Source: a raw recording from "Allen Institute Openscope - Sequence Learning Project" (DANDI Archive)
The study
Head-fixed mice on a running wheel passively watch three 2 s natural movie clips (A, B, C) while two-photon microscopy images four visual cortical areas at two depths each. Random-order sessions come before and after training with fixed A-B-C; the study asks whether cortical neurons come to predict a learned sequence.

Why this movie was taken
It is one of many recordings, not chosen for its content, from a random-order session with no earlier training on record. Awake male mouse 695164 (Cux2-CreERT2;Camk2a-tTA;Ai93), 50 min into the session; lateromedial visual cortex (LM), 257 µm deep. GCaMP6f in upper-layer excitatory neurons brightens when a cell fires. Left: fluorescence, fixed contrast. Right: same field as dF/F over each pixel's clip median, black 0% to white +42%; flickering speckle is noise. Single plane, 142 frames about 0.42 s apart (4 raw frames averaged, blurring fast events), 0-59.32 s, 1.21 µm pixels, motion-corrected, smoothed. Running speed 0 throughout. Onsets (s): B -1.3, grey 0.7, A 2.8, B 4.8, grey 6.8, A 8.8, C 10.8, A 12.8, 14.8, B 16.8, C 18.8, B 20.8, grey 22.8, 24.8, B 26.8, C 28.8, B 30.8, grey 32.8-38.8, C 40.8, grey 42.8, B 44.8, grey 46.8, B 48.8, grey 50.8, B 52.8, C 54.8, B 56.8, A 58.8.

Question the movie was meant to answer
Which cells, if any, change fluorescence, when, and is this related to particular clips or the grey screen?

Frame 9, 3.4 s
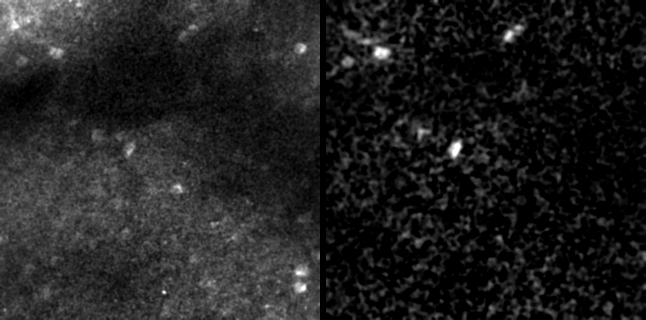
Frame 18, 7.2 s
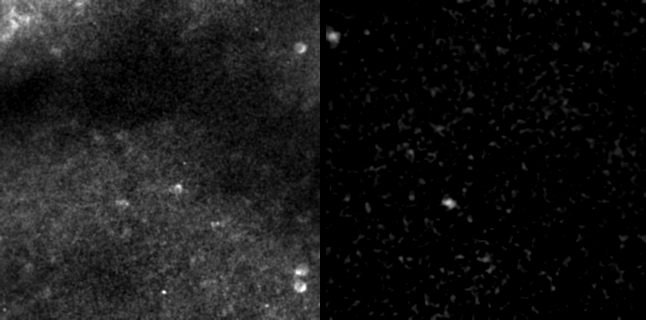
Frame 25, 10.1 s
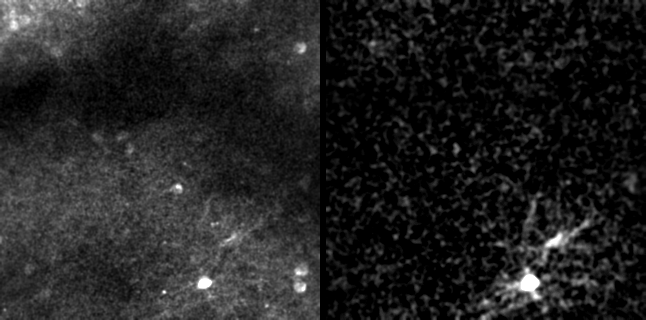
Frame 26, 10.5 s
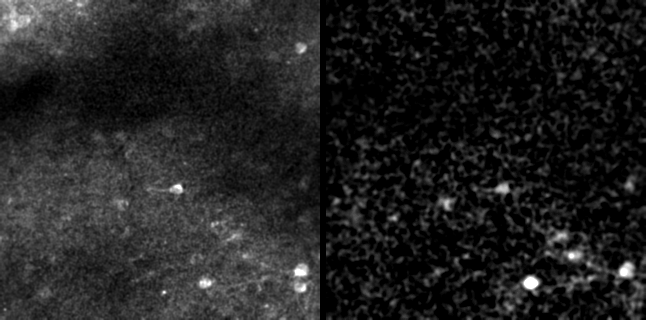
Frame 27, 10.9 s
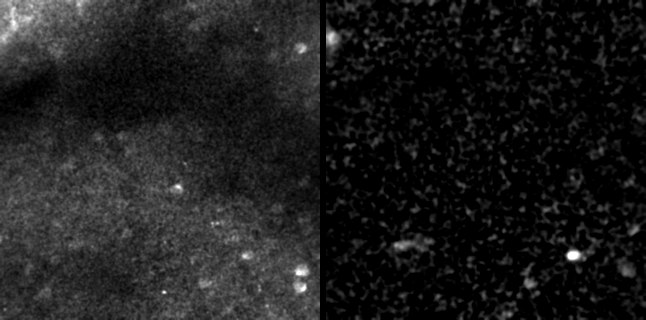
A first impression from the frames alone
One cell marks the end of every complete A clip, with very unequal size. Seen: it rises at 4.6, 10.5-10.9, 14.7 and 16.8 s, late in all four complete A clips, whether B, C or A follows, and saturates only once. The notes' label shuffle made this the firmest link. Inference: reliable timing with unstable gain suggests late-A visual drive whose size is set by network state or by proximity to spike threshold. The last A is cut off too early to test it.

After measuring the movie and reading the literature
One cortical cell fires as clip A ends
In one minute of imaging, a single cell in a mouse's visual cortex lit up near the end of all four full showings of one film clip and during none of 24 other stimuli, once much more brightly than the other three times, which is an ordinary pattern for cells watching repeated films.

What cannot be tested comes first: this minute holds only four complete A clips, all in its first 17 s, with no pupil record. The cause of the response size is therefore open, and the whole-session hit rate the first reader asked for is unavailable.

What is seen is clear. One compact, soma-sized spot in LM brightens near the end of 4 of 4 complete A clips and above threshold in 0 of 24 other stimuli. Peaks are 0.22, 0.57, 0.22 and 0.16 dF/F against noise of 0.028. The footprint is stable, the tissue does not shift and the fluorescence panel is unsaturated. Changing the ROI and window keeps A at 4/4 in all 20 settings; wider ROIs let in one non-A hit in four. Corrected over 29 ROIs, three clips and three windows, the label shuffle gives p = 0.002. Shifting the stimulus sequence in time, also corrected across the field, matched it in 0 of 131 shifts. B, C, A and B followed, in random order with no training on record, so prediction of the next clip is very unlikely.

The best reading is a visual response to the last part of clip A, about 80%. An A-specific offset response is the main rival, about 15%: the fourth event lies in the frame stamped 0.03 s after A ended, while the large one began before it. Four-frame averaging leaves onset uncertain by about 0.25 s.

The size difference is real but is mainly one large event among three small ones. Simulated equal events cut into these frames never became so unequal. Nor is it unusual: the noise-corrected CV is 0.62 here and 0.64 in one C-locked cell of the same mouse, though three other reliable cells vary less, 0.19-0.32. A shared state is unproven either way. The large trial had the most co-activity elsewhere among A trials, yet a neighbour was large on trials 2 and 4 while this cell was smallest on 4.

Repeatability is limited. Eight days later the registered position is silent in 0 of 9 A clips, although the plane may differ; a different cell there fires late in A on 7 of 9. No late-A cell of this reliability was found in V1 of this mouse or AM of another.

The nearest opened paper, PMC8397750, already describes movie responses in V1 as episodes steady in time and variable in rate; PMC10619982 shows segment-specific firing in nearly all LGN, V1 and AM-PM cells. Only a single LM example is left as new. The record holds no analysis of it and no source paper was found.

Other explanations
1) A-specific offset response (about 15%). For: fourth event is only in the frame at phase 2.03 s; start-stamp fits reach 2.02 s. Against: large trial already at 0.30 in the frame at phase 1.72 s; no response at the ends of B, C or grey (0 of 24). The timestamp convention is unknown, so this stays open.
2) Chance or selection (about 3%). For: four trials in one 17 s block, post hoc window, silent 8 days later. Against: field-wide p 0.002, circular shift 0/131.
3) Cross-talk from the large neuron at y282 x205 (about 1%). For: it was still raised in the target's frames on trials 2 and 4 (4.3 and 3.7 MAD). Against: at trials 1 and 3 it was at 0.8 and -0.6 MAD while the target fired; separate compact footprint, local surround subtracted, correlation 0.16.
4) Motion or focus (<1%): a check.
5) Prediction of the next clip (<1%): random order, no recorded training, next stimulus differed.
Causes of size: shared state - the large trial had the most late co-activity elsewhere among A trials (0.17% of pixels vs 0.01-0.05%), which is for it; but the neighbour was large on trials 2 and 4 while the target was smallest on 4, which is against one common gain. Adaptation fits trial 4 (A straight after A) but trial 3 equals trial 1. With n = 4 none is excluded.

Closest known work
Nearest: PMC8397750 (opened; Xia et al. 2021): V1 layer 2/3 excitatory cells answer repeated natural movies with sparse episodes (median about 0.6 s) that are steady in time but vary in rate across trials and weeks; it cites older work for well-timed but stochastic episodes. Same: brief movie-locked event, steady time, unsteady size. Differs: V1, GCaMP6s, longer movie, many trials, focus on weeks. What is left as new: only one example cell in LM with 2 s clips in random order.
PMC10619982 (opened): 97% of LGN, V1 and AM-PM neurons selective for movie segments, also when immobile. Differs: electrophysiology, passages read do not concern LM.
PMC7018721 (opened): sparse V1 responses to natural images with trial-to-trial variability; still images.
PMC8397766 (not opened, abstract): V1 movie responses drift across sessions; a possible reason for silence 8 days later, as is a different plane.

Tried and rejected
Duplicate frames, shifts, saturation: no artefact. Surround and dendrite traces: no cross-talk that explains all four events. Frame averaging: cannot make equal events this unequal, but does prevent exact onsets and spike counts. Onset fits with three decay times and two timestamp conventions; the large trial fits imperfectly, and exact onset stays uncertain by about 0.25 s. Wider ROIs gave one non-A hit (4 of 20 settings). Registered-position search 8 days later: no response. The sensitivity there is calculated, and of seven other positions two were strongly active (z 34 and 37), one moderately (10.9) and four not, so lost tuning and a changed plane cannot be separated. More early activity in the field: only a mild decline by thirds, 0.09, 0.07, 0.06%. Corrected on checking: my earlier statement that the neighbour always peaks 0.4-0.8 s before the target is wrong for trial 3, where it peaks at phase 2.35 s. Later lines of a check failed and were rerun as a check.

